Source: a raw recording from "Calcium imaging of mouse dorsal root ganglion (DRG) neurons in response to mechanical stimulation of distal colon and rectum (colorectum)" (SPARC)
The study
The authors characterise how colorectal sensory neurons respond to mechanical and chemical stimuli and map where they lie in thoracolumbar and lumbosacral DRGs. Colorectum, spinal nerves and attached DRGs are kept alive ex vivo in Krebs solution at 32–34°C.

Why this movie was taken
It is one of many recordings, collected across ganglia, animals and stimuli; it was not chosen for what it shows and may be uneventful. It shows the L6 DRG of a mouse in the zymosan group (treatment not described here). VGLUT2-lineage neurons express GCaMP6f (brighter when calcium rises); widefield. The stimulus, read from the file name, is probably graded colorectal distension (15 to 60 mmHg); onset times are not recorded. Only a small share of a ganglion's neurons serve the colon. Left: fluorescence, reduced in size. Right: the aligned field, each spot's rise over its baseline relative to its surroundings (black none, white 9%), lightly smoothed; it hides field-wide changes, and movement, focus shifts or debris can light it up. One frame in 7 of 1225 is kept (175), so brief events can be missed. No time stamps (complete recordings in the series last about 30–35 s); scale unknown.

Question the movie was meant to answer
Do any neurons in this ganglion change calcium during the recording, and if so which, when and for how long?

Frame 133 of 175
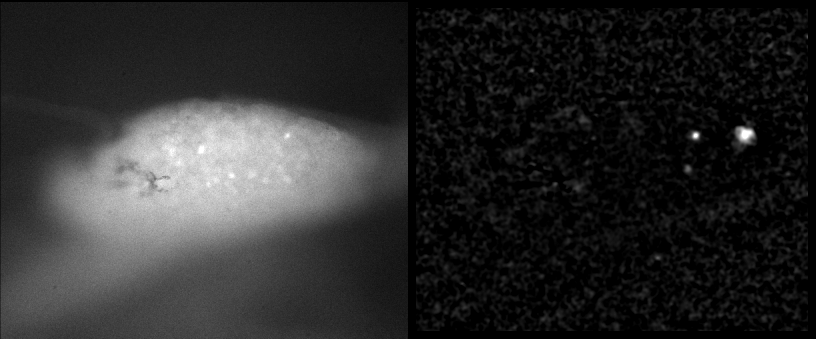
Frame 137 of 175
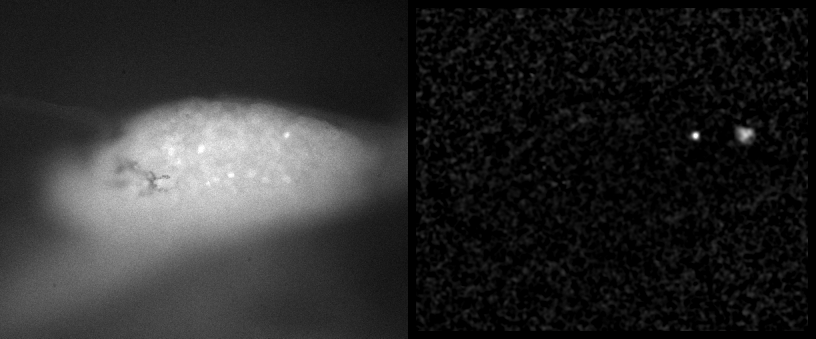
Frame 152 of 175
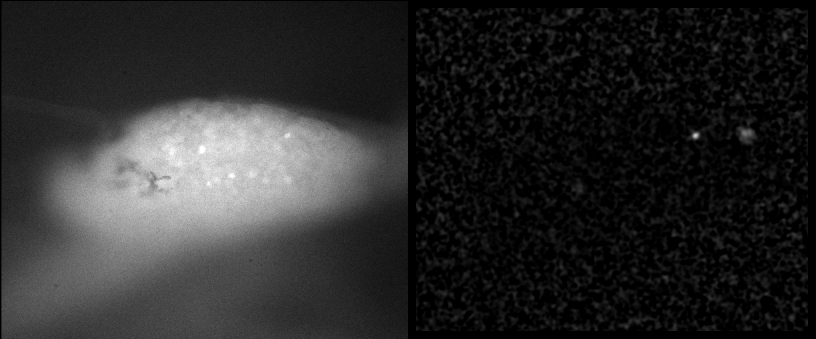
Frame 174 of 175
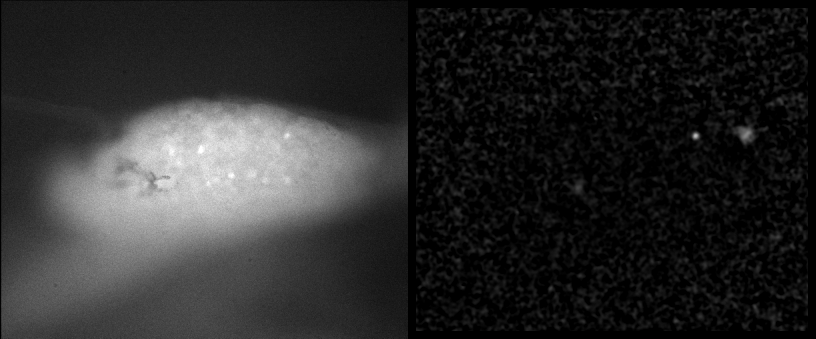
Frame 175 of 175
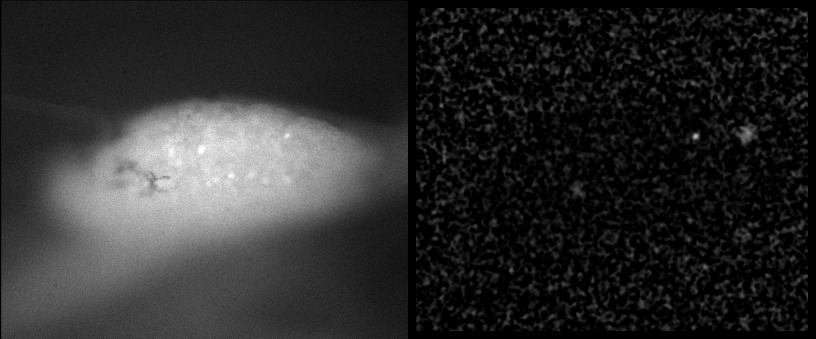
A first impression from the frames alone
The repeat responder stays high long after the third episode should have ended. Seen in the frames and notes: this soma's first two responses turned down after about 25-27 kept frames. In the third, the ganglion moved back at about 132, also about 25 frames after the jump, yet the soma was still about 15-17% above rest at 175. Its own earlier decay (half lost in about 0.5 s after the first episode) makes slow clearance unlikely. Inference: afterdischarge, zymosan-related sensitization, a plateau or mitochondrial calcium tail after stronger firing, or pressure that did not fall. A stretch afferent passing from time-locked to outlasting firing after one stronger step would be a useful single-cell sign of sensitization.

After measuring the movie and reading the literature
Colon nerve cell stays lit after stretch ends
One sensory nerve cell that dimmed within a couple of seconds after two gut stretches stayed bright for more than eight seconds after a third, stronger-looking one; why is unknown, and nothing here ties it to inflammation.

What is missing comes first: there is no pressure log, spike record, full-rate trace or repeat trial of this cell, so the cause of the tail is untested.

Colorectal afferents normally signal stretch while it lasts. In this L6 ganglion one small soma (S) does so after two steps and not after a third. The deposited film was already aligned, so steps were recovered from dust and border positions: movement at about frames 8 and 41, most strongly at 107, returning at about 132. Each lasts about 25 kept frames, matching the published 5-s steps at about 0.2 s per frame. A slot near 74 shows no movement in either L6 file, so pressures are inferred.

S decays with constants of 4.5 and 6.3 frames after the first two steps. In the third it peaks at 18%, sags to 15%, passes release without a drop, and is 12.9% above rest at frames 170-175. Of four somas responding to that step, S keeps 87% of its pre-release signal, B 44%, C and E none. So the tail is near-full in 1 of 4.

Controls exclude focus, drift and clipping. Keeping one frame in 7 cannot create a tail across 43 kept frames, but it can hide spikes. Ratioing to a ring and projection through an unfocused ganglion lower the percentage, not its time course; light from a cell above or below S cannot be fully excluded, though the spot's centre and size do not change.

Why? Fast clearance earlier suggests continued calcium entry, most simply firing. B shows three jumps above its null after release, compatible with brief firing. But in S the test for discrete events gave one marginal jump, its noise is barely outside controls, and its tail does not follow B or C. A slow calcium plateau after heavy firing fits the smooth decline; DRG neurons can plateau after more than 50 spikes (PMC6709205). I lean to firing at 45% against 35%. Incomplete release remains possible: F rises late.

The zymosan link is not supported. A saline T13 soma is at 8.7% about 32-35 frames after its last step, from 9.8% before release. It was already at 6.7% before that step, so it is an imperfect match, but it shows that staying high does not need zymosan.

The parts of the source paper read do not describe such tails; Fig. 6B could not be seen. Searches found no exact match. The observation is real: one cell, one step, of a known kind.

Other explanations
1. Non-spiking slow calcium clearance (large-load plateau), about 35%. For: smooth decline from 114 across release, larger peak, few fluctuations; DRG transients after more than 50 spikes can plateau during decay (PMC6709205). Against: peak only modestly above step 2, which cleared fast; an initial fast fall at release would be expected. 2. Pressure not fully released, trapped fluid or colon contraction, about 12%. For: no log; B stays partly high, F rises late. Against: ganglion returned at 132; B fell; C and E reached rest. 3. Cell damage or abnormal calcium handling, about 5%. 4. Focus, drift, clipping or display, under 3%: excluded by controls. Zymosan sensitization is not an alternative to these but a claimed cause: untested here (one cell, no matched control), and not supported, since a saline soma also stays high.

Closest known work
Nearest: PMC6709205 (opened, keyword passages): DRG GCaMP6s transients after more than 50 spikes can show a plateau during decay, and mitochondria contribute to recovery with large loads; same cell class in the broad sense and same kind of signal, but parvalbumin neurons, electrical stimulation and a different indicator. Left as new: only that it is seen in one colorectal afferent after distension. PMC6513768 (opened in part): same preparation, L6, GCaMP6f, 5-s steps; no post-release tail in the parts read. PMC7991386 (opened in part): same, with spike-transient duration. PMC5117853 (opened, passages): inflammatory soup changes cutaneous afferent GCaMP3 responses; no matching tail in passages found. PMC3791392, PMC5754853, PMC13254814 (opened, keyword passages only): visceral afferents; my keywords found no matching afterdischarge. PMC4220011: not opened, search abstract only.

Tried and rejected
Phase-correlation alignment locked near zero, replaced by high-pass cross-correlation. The left panel proved already aligned, so motion was read from border and dust. Rejected: drift, focus, clipping, random-ROI noise. My earlier reading that raised noise in S's tail supports spikes is withdrawn: controls reach 0.60% and one shows a similar relative rise. Bumps in C at 145 and 159 withdrawn as events. S not found in Lyr2. Saline ganglion cross-correlation too coarse; step timed from an intensity patch at (251,43).

